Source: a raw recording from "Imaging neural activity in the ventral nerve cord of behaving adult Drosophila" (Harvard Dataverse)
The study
The authors open the dorsal thorax of adult flies to record neural activity by two-photon microscopy in the nerve cord and neck connective while the legs stay free to move.

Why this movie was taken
One of many whole trials collected to learn when Moonwalker Ascending Neurons (MANs), which project from nerve cord to brain, are naturally active. A tethered female stands on an air-supported ball. Left: x-z cross-section of the neck connective (horizontal 0.104 µm/px; vertical is depth, scale unknown). GCaMP6s (cyan) reports calcium; tdTomato (red) does not depend on activity; overlap is white. The line labels a dorsal and a ventral pair, but spots are not identified and may include other axons. Shifts or changes shared by both colours suggest tissue motion, which is not corrected. Right: infrared side view; computed yellow tint marks pixels that moved; black where video is missing. 300 frames, 0.821 s apart, 0-245.4 s (video from 0.8 s); each left image averages 2 scans. One camera snapshot per frame, so steps and walking direction are not resolved. No air puff was detected; there is no control.

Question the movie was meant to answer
Does calcium in any labelled axon change during the trial, and if so, alongside what behaviour?

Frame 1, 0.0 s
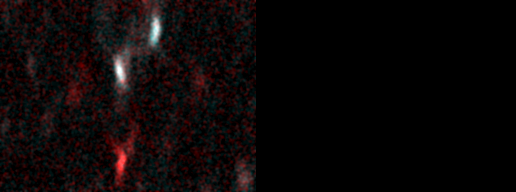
The neck connective is the cable of axons joining a fly's nerve cord to its brain, and here it is cut optically across its width and depth, so each labelled axon appears as a spot stretched in depth, probably mostly by two-photon blur. Moonwalker Ascending Neurons send axons up this cable, so spikes passing through would carry nerve-cord signals, perhaps about the legs or body state, to brain circuits. Spikes open voltage-gated calcium channels; calcium binding makes GCaMP6s brighter, and its signal typically takes a second or more to fade, so scans 0.8 s apart can follow bursts but not single spikes. tdTomato marks the same axons regardless of activity, so a GCaMP6s rise without a matching tdTomato rise would suggest a real calcium change.

At the start, two neighbouring profiles carry both proteins, the shallower with relatively more GCaMP6s. They could be the dorsal pair, but that is a guess. A deeper profile shows strong tdTomato and almost no GCaMP6s, consistent with low resting calcium or with weak indicator expression. Fainter profiles flank them. One frame cannot separate activity from expression, and there is no video yet, so the fly's behaviour is unknown. The test is whether any axon's calcium changes, and during which behaviour.

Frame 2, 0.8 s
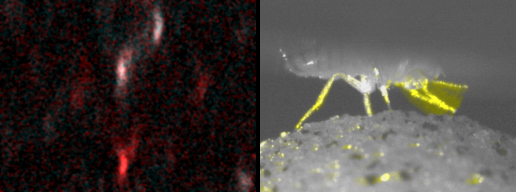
The two neighbouring axons probably held less calcium than at the start: their GCaMP6s dimmed more than their tdTomato, so both profiles shift from GCaMP6s-rich or balanced toward tdTomato. A loss of this size over 0.8 s could be the decay of a burst that ended around the start of recording. However, the profiles also changed shape and shifted slightly in both markers, so the tissue moved and part of the dimming may come from axons leaving the scanned plane. The deeper profile keeps its strong tdTomato and shows no GCaMP6s rise.

The first video shows the fly active. The legs at one end of the body, probably forelegs near the head, swept through a wide arc, the other visible legs moved too, and the ball turned a little. This fits stepping or a foreleg movement such as grooming; one snapshot cannot decide. Earlier behaviour is unseen, so the calcium fall cannot be tied to the start or end of movement.

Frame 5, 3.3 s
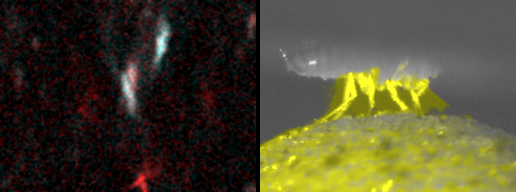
Calcium probably rose in both neighbouring axons at the end of this interval, after the fly had begun moving vigorously. GCaMP6s kept fading relative to tdTomato until 1.6 s, fitting the decay of an earlier burst, and stayed low at 2.5 s. By 3.3 s it had brightened sharply in both profiles without a matching tdTomato rise, which movement through the scan plane alone would not easily produce. In the deeper of the two, a GCaMP6s-rich strip now lies beside a tdTomato-rich one, so that profile may contain two axons, only one of them active.

Legs along the whole body changed position and the ball began turning strongly by 2.5 s, so the fly was pushing the ball, probably by walking. The calcium rise came one scan later, as movement continued. GCaMP6s lags spiking, so this order does not show which came first. The tissue also moved: the deepest profile slid partly out of view, with no GCaMP6s rise in what remains.

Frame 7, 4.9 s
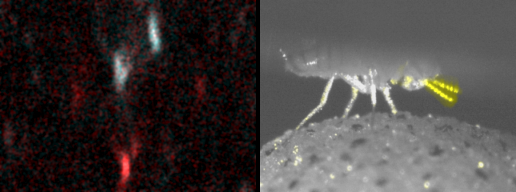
Calcium stays raised in both neighbouring axons as the fly stops pushing the ball. Both profiles remain GCaMP6s-rich at 4.1 s; by 4.9 s the deeper of the two looks more balanced with tdTomato, perhaps the start of a decline. GCaMP6s fades slowly, so lingering calcium from earlier spikes could explain this without continued firing. The deepest profile returns to view with strong tdTomato and still no GCaMP6s, so a brightening shared by all axons is unlikely.

At 4.1 s every main profile appears twice with a similar offset, so the tissue probably jumped between the two averaged scans. This weakens my earlier suggestion that the deeper neighbour contains two axons.

The ball turns less by 4.1 s and is almost still by 4.9 s. The other visible legs then stand in place while the forelegs stretch ahead of the head, off the ball. Foreleg rubbing is a likely reading. High calcium therefore spans the end of probable walking and the foreleg movement, and cannot yet be assigned to either.

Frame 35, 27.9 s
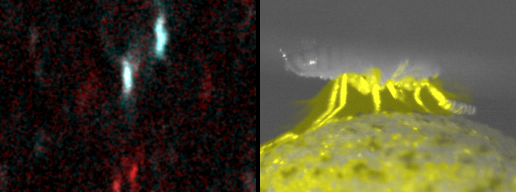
Calcium in the two neighbouring axons follows whole-leg movement on the ball, not the foreleg movement. Between 4.9 and 9.0 s both lost most of their GCaMP6s while tdTomato stayed visible, halving in roughly 2-3 s, as expected if spiking fell and calcium was cleared. They stayed low through 24.6 s while the forelegs kept working ahead of or against the head, probably grooming, and the other visible legs stood on a still ball. The high calcium at 4.9 s was therefore probably left over from the preceding bout.

At 25.4 s all visible legs move and the ball starts turning, probably walking; GCaMP6s is still low at 26.3 s, bright in both axons by 27.1 s and brighter at 27.9 s. This second pairing strengthens the link, and again visible movement comes before the calcium rise, here by about 1.6 s. The slow rise of GCaMP6s could account for some of that delay, so the first spikes may have come nearer the start of movement. The tissue shifted too, yet tdTomato did not brighten to match, and the deepest profile, now partly out of view, shows no clear GCaMP6s rise yet.

A faint, paler strip recurs beside the deeper neighbour, so a second fibre there is again plausible.

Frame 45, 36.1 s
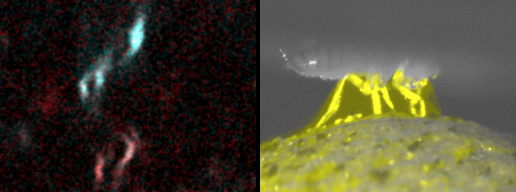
Both neighbouring axons probably keep firing as the bout of leg movement goes on. Their GCaMP6s stays high relative to tdTomato for about nine seconds, longer than one short burst would usually leave behind. All visible legs keep changing position while the ball turns strongly at 33.7 and 34.5 s and less at 32.0 and 36.1 s. This fits walking in spurts, but calcium does not clearly follow each spurt, perhaps because GCaMP6s decay smooths it.

The deepest profile now shows its first clear calcium rise, and it is gradual. Its GCaMP6s, relative to tdTomato, roughly doubles by 28.7-29.5 s, one to two scans after its neighbours brighten, is nearly four times the resting level at 32.0 s and about six times at 34.5-36.1 s. Its earlier darkness therefore reflected low calcium rather than missing indicator. Two faint tdTomato-rich fibres to either side mostly stay unchanged, which argues against light spilling over from the bright pair. The slow climb could mean that calcium accumulates with sustained activity, though movement of a different fibre into the plane cannot be fully excluded.

Several profiles double at 29.5, 30.4 and 36.1 s, so tissue jumps probably explain most of the apparent extra fibres.

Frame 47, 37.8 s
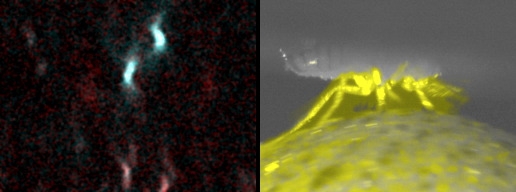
Both neighbouring axons probably keep firing as the fly speeds up. Their GCaMP6s stays dominant over tdTomato, extending the high-calcium period to about ten seconds of leg movement. At 36.9 s their profiles are split and bent as the connective moves during scanning. By 37.8 s each is compact and brighter, but the two averaged scans now overlap better there, so this need not mean a further calcium rise.

All visible legs change position, the ball turns more strongly than at 36.1 s, and by 37.8 s its marks and the forelegs blur, showing fast movement, probably vigorous walking. Calcium shows no clear matching step, perhaps because these axons signal that a bout is under way rather than its speed, or because GCaMP6s smooths the change.

The deepest profile stays pale, so its weaker rise probably persists. At 37.8 s it appears as two while the shallower pair stays single: either two deep fibres, or a tissue jump after the shallow rows were scanned.

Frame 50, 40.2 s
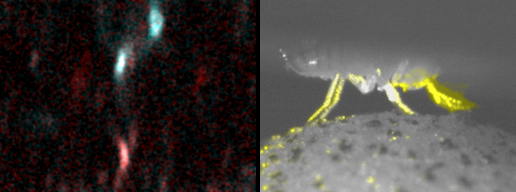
The fly ends its bout and goes back to foreleg movement, while calcium in the two neighbouring axons has only begun to fall, if at all. All visible legs still move at 38.6 s, but the ball slows through 39.4 s and is almost still at 40.2 s, when the middle and hind legs nearly hold their stance and the forelegs reach out ahead of the head, probably rubbing.

The shallower axon stays GCaMP6s-dominated, and the deeper one looks more balanced with tdTomato. As after the first bout, slow clearance of calcium and slow GCaMP6s decay could sustain this signal without further spikes.

The deepest axon reaches its highest calcium of the bout at 38.6 s and then falls sooner than its neighbours, losing nearly half of its GCaMP6s relative to tdTomato by 40.2 s. It looks tdTomato-dominated again, but still holds about five times its resting level, so its response is declining rather than over. It is now mainly a single profile, as are the neighbours, which favours a tissue jump for its earlier doubling. A faint tdTomato-rich strip still flanks the deeper neighbour, keeping a second, less active fibre plausible.

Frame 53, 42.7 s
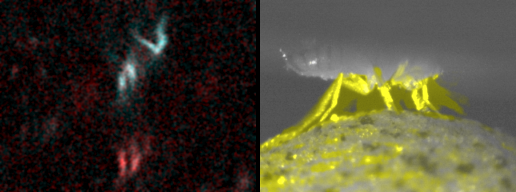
The fly breaks off its foreleg movement and starts another bout after a pause of only about a second, too short for calcium in the two neighbouring axons to clear. At 41.0 s the forelegs have been drawn back beneath the head and the ball begins to turn; by 41.9 s all visible legs have moved and the ball turns more strongly, continuing at 42.7 s, probably walking.

The deeper neighbour is nearest balance with tdTomato at 41.0 s and slightly more GCaMP6s-rich at 41.9 s, while the shallower one barely changes. This could be renewed firing on top of leftover calcium, but the dip is small enough to be tissue movement. At 42.7 s both still carry strong GCaMP6s, though the connective jumped during scanning, splitting or bending every main profile.

The deepest axon keeps leftover calcium from the last bout, still about four times its resting level but slowly falling, with no clear new rise as this bout begins. Its fall shows that the start of ball movement alone does not at once drive it.

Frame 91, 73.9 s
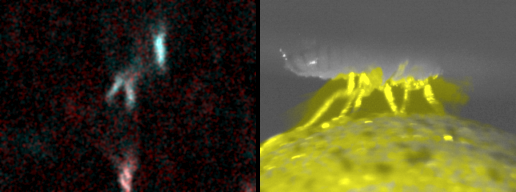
Both neighbouring axons probably keep firing, or fire repeatedly, as leg movement dominates. The visible legs keep taking new positions and the ball turns through almost all of this half-minute, so the fly is probably walking. It halts once, briefly: at 51.7 s the ball is nearly still and the middle and hind legs move little while the forelegs reach ahead of the head. Both axons keep high GCaMP6s through this halt, which is shorter than the few seconds their calcium took to clear after the first bout. The ball also slows around 62.4 s, with the deeper axon nearer balance at 63.2 and 73.9 s, a modest dip that tissue movement could also produce.

The deepest axon behaves differently. It loses calcium through 49.2 s, almost to its resting level, although the legs keep moving, then climbs to about six times rest by 58.3 s, falls by about half by 62.4 s, rises again at 64-66 s, and is as high as seven times rest at 73.0 to 73.9 s. It therefore swings on its own schedule while its neighbours stay high, which weakens my idea that sustained activity alone recruits it; turning or load are possible alternatives, but these views cannot test them.

Doubling switches between profiles, again favouring tissue jumps over extra fibres.

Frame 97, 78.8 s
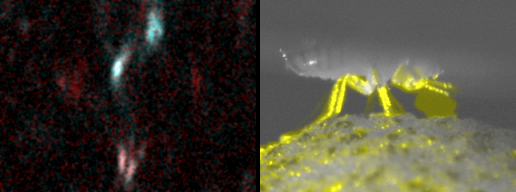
Calcium in both neighbouring axons probably dipped and then rose again as the fly slowed and resumed its bout. GCaMP6s weakened relative to tdTomato by 75.5 s, leaving the shallower axon near balance and the deeper one tdTomato-rich; at 76.3 s both were still below their earlier level. By 77.1 s GCaMP6s dominated again and stayed strong through 78.8 s. Movement through the plane can dim both markers, but would not easily reverse their ratio, so a brief drop in firing, then renewed spiking, is likelier, though the fall is steeper than after the first bout and tissue movement may exaggerate it.

The ball slowed progressively to 76.3 s, turned more strongly at 77.1 and 78.0 s, then slowed at 78.8 s as the forelegs reached ahead of the head, perhaps to rub. Slowing cannot be the whole cause of the dip: the ball came closer to a stop at 40.2 and 51.7 s without one. A change in the kind of leg movement around the slow moment is possible but not resolved.

The deepest axon shares little of the dip and stays raised throughout, about five to seven times its resting calcium. All three profiles double at various moments, so the connective is still jumping.

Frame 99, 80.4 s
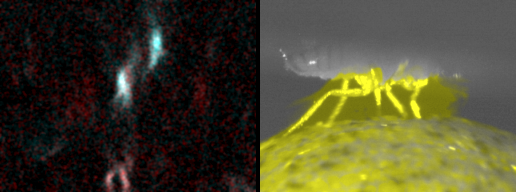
Both neighbouring axons probably keep firing as the fly abandons its brief foreleg reach and goes back to vigorous leg movement. By 79.6 s the forelegs have folded back beneath the head and the other visible legs have moved; by 80.4 s all visible legs hold new positions and the ball blurs as it turns fast, probably under strong walking. GCaMP6s stays dominant in the shallower axon and strong in the deeper one, but neither shows a clear step up as the ball speeds up. Calcium may already have been high from the renewed firing at 77.1 s, so this again argues against a simple report of speed.

The deepest axon also holds steady. It is pale rather than purely tdTomato-rich, at about six to seven times its resting GCaMP6s level, so its calcium was already raised before this fast spurt and does not step up with it. All three profiles shift deeper together, which fits the whole connective moving with the body. At 79.6 s a tdTomato-rich strip borders the deeper neighbour and only a trace remains by 80.4 s, so a less active second fibre remains possible but unproven.

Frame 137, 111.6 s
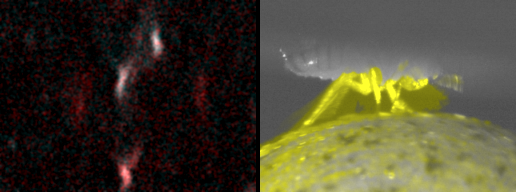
Calcium in both neighbouring axons falls twice while the fly keeps turning the ball. The first fall is brief: GCaMP6s drops to tdTomato-rich levels in both at 82.9-83.7 s and is strong again by 84.5 s. It then stays high until about 99 s. From 100 s both axons lose calcium together, reach less than half their earlier level by 102.6 s, recover partly at 105.9 s, sink further to near resting levels at 109.2 s, and are already rising again at 111.6 s. tdTomato remains visible, so movement out of the plane alone is unlikely.

The ball turns at every sampled moment, blurring at 82.1 and 85.4 s, and it slows only briefly around 87 and 104 s. The middle and hind legs keep moving even when the forelegs reach ahead of the head at 109-112 s, which fits swinging legs during walking better than a grooming pause. So the fall does not mark stopping, and whole-leg movement alone is not enough to keep these axons firing. They may report one kind of leg movement that this view cannot separate from another.

The deepest axon stays raised through most of this, highest around 88-96 s, and holds about five to six times its resting calcium at 104-106 s while its neighbours are low. It clearly does not simply copy them.

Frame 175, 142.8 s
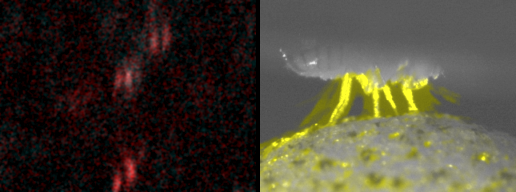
Calcium in both neighbouring axons rises and falls again although the fly never stops moving. GCaMP6s dominates both from 114.9 s, peaks near 119-120 s, and has fallen to tdTomato-rich levels by 125.6 s. Two weaker rises follow near 131.3 and 134.6 s, each about half the first, perhaps because firing was briefer. From 137.9 s both are tdTomato-rich again, and by 139.5-142.0 s their calcium is almost as low as during the foreleg movement at 10-24 s.

The ball keeps turning and all visible legs keep taking new positions at every sampled moment. A foreleg often reaches ahead of the head, but the other legs move with it, so this looks like stepping rather than grooming. The ball turns more slowly at 118.2 and 142.8 s, yet the fly does not settle even then: legs along the whole body move at 142.8 s. Near-resting calcium during continuous leg movement is strong evidence that turning the ball is not what these axons report.

The deepest axon is only modestly raised, sinks almost to its resting level at 134-137 s, and is somewhat higher at 139.5-141.2 s while its neighbours are at their lowest. Its calcium again changes independently.

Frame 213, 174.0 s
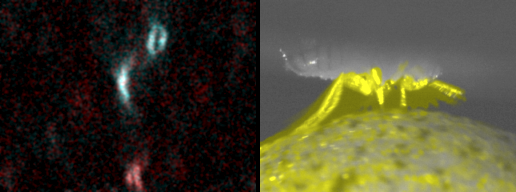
Both neighbouring axons probably fire again, in several bursts, fall silent long enough to lose most of their calcium, then fire once more. GCaMP6s rises from 143.6 s to a peak at 146.9 s, sags to about half at 151-151.8 s, jumps back by 152.7-153.5 s, sags again near 157 s and is high from 158.4 to 165.0 s. It then falls steadily, to tdTomato-rich levels at 169.1 s and lowest at 172.3 s, before returning at 173.2-174.0 s. Because tdTomato remains visible during the dip, a real calcium fall is likelier than axons leaving the plane.

The ball turns throughout, so neither the long fall nor the recovery marks a stop or restart. Instead the rises tend to come as the ball briefly slows: it turned least at 142.8, 151.8, 157.6 and 173.2 s, and calcium jumped in the same scan or the next. A fly switching from one kind of leg movement to another, such as reversing or pushing the ball, would slow like this, but direction is not resolved here. In earlier recordings from this line, moonwalker ascending neurons responded more strongly during ball pushing and backward walking than during forward walking [PMC10076225].

The deepest axon moves the other way late on: its calcium roughly doubles by 168-169 s, to about five times rest, as its neighbours fall.

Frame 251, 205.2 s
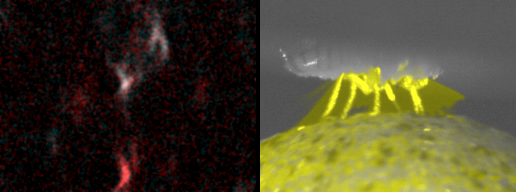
Calcium in both neighbouring axons falls and recovers several times while the fly keeps moving its legs. GCaMP6s fades relative to tdTomato from 176 s to a low at 180.6 s, recovers partly at 182.2-183.8 s, dips again at 184.7 s and is high by 187.1 s. It sags near 189 s, dominates both at 191-194.5 s, weakens around 196-197 s, peaks again at 201.9 s and is much weaker at 205.2 s. tdTomato persists in each dip, so a drop in spiking is likelier than axons leaving the plane. The two rise and fall largely together, the deeper one simply keeping a lower ratio, so shared input is likely.

These falls do not follow stopping: the ball blurs at 184.7 and 205.2 s with calcium reduced. Several recoveries again come as or just after the ball slows, as at 180.6, 186.3 and 190.4 s. This repeats the pattern before 174.0 s and favours a signal tied to a kind of movement that begins at these slow moments, with GCaMP6s lag blurring the timing.

At 200.3 s two similarly spaced pairs appear, probably one pair after a large tissue jump, though their differing ratios leave other fibres possible. The deepest axon sinks almost to its resting level at 180-183 s, climbs to about five times rest at 187 s, then slowly declines.

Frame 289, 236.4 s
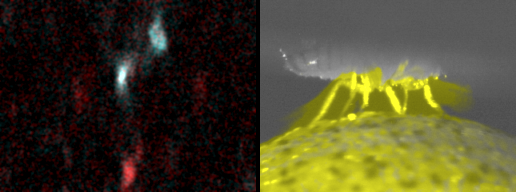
Calcium in both neighbouring axons stays low at first, rises strongly, collapses as the fly stops driving the ball, then rises again as it restarts. Both are tdTomato-rich through 212.6 s although legs and ball move, adding to the mismatches during movement. GCaMP6s returns at 213.4 s, just after the ball briefly slows, and dominates both to 226.5 s as legs change position and the ball turns, blurring at 220.8 s.

The clearest contrast comes next. The ball stops at 227.3 s, apart from one brief movement at 229.0 s, and the forelegs work around the head, probably grooming. GCaMP6s halves in about three seconds and reaches its floor by 234 s while tdTomato stays. Legs and ball move again from 234.7-235.5 s; GCaMP6s is rising at 235.5 s and strong at 236.4 s. Stopping is therefore reliably followed by calcium loss, but ball motion alone is not enough to predict firing.

The deepest axon keeps an independent course while the fly moves, paling at 221.6-222.4 s, but it too falls to its resting level during the halt and begins to rise at 236.4 s. Two faint tdTomato-rich fibres to either side mostly keep unchanged GCaMP6s, so these are probably not brightness changes shared by all axons.

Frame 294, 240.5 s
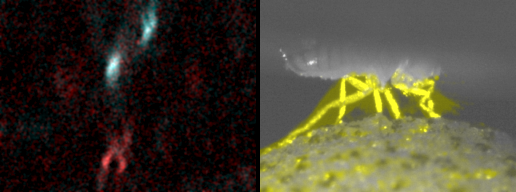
Both neighbouring axons probably keep firing as the new bout of leg movement continues. GCaMP6s stays dominant over tdTomato in each for the four seconds after the restart, which fits ongoing spiking better than one brief burst. All visible legs repeatedly take new positions, as expected in walking, and by the end a hind leg stretches far behind the body. The ball turns strongly at 236.4 and 238.8 s and less at 238.0 and 240.5 s, yet calcium shows no matching swings. This again fits a signal tied to the bout rather than to its speed, though GCaMP6s could smooth such short spurts.

The deepest axon joins within a scan or two of its neighbours this time. Its GCaMP6s, relative to tdTomato, climbs from the resting level of the halt to about five times that by 238.0-238.8 s, then loses half by 240.5 s. Because it follows a clear resting baseline, this is probably a real calcium rise, but the connective is jumping: the neighbours smear together at 238.0 s and double at 238.8 s, and the deepest profile doubles at 240.5 s while they stay single.

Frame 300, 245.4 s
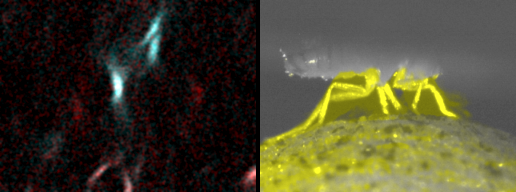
Both neighbouring axons probably keep firing to the end of the trial, about ten seconds into the leg bout. GCaMP6s dominates tdTomato in both while all visible legs keep taking new positions, probably walking. The ball turns less around 242.9 s and strongly at 244.6 and 245.4 s, without clear matching calcium changes.

The deepest axon brightens a second time in this bout. After its early rise had faded to about three times the resting level, it is clearly paler from 243.8 to 245.4 s, at six to seven times rest, as GCaMP6s joins. Two rises within one bout, while the neighbours stay steadily high, argue against a simple late recruitment by sustained activity and favour some changing feature of the movement, though a different fibre entering the plane remains possible. At 244.6 s the pair appears twice with matching spacing and ratios, as a tissue jump would produce.

Over the trial, calcium clearly changes in the neighbouring pair and often accompanies leg bouts, but mismatches, unknown axon identity and unresolved walking direction leave its message open.

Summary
Axons in the neck connective carry spikes between nerve cord and brain; spikes let calcium in and brighten GCaMP6s, while tdTomato marks axons regardless of activity. Two neighbouring axons changed calcium together repeatedly. It probably fell from the start, rose by 3.3 s as the fly drove the ball, and was low through the foreleg movement on a still ball until 24.6 s. Legs and ball moved again from 25.4 s; calcium was high from 27.1 s and mostly stayed so to about 99 s, through brief halts at 40.2 and 51.7 s and with dips at 75.5 and 83.7 s. From about 100 s it fell and rose repeatedly, to lows near 109, 126, 142, 172, 181 and 212 s, although the ball kept turning. It then collapsed when the fly stopped at 227-234 s and was strong from 236.4 s to the end. A deeper axon held little calcium while the fly was off the ball or still, rose gradually from about 28.7 s, and stayed raised, at about three to seven times rest, through most of the movement, with its own swings.

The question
The movie answers partly. Calcium clearly changes in the neighbouring pair, because GCaMP6s swings while tdTomato persists and two faint flanking fibres mostly stay unchanged. All three main axons are lowest during the long still periods with foreleg movement, probably grooming (10-24 and 231-234 s), and the pair brightens at the same scan as, or within two scans after, each restart of ball movement (3.3, 27.1 and 235.5 s). But movement is not sufficient: between 41 and 226 s the ball almost never stops, yet the pair is low for about a fifth of that time, as low near 142 s as during grooming. Axon identity, walking direction and whether spiking leads or follows movement remain unknown, so the movie cannot show when MANs specifically are active or what they report.

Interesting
During continuous movement, most sharp calcium rises in the pair came as the ball briefly slowed or one scan later, as at 143.6, 152.7, 158.4, 173.2 and 213.4 s. The axons might start firing when the fly switches to another kind of leg movement. In other work, moonwalker ascending neurons responded more strongly during ball pushing and backward walking than during forward walking [PMC10076225]. In an earlier trial of this fly, the same pair stayed low through about 40 s of ball turning and rose within about two seconds of an air puff. Moderate confidence in the timing, which was noticed after the fact; low confidence in the cause. Continuous ball tracking with direction would test this, and silencing identified MANs would test their function.

The deeper axon does not copy its neighbours: at 104-106 and 168-169 s it was raised while they were low, and near 49 and 181 s it sank almost to rest while the legs kept moving. It may need a particular movement, turning or load. Moderate confidence that it varies independently, low in the cause, because tissue jumps could bring in another fibre. Motion-corrected volumetric imaging with leg tracking would test this.

The neighbours rise and fall together within a scan; the deeper one simply keeps a lower ratio, which differences in indicator level or input strength could explain. They probably share input. Tracing both axons and comparing left and right turns would help.

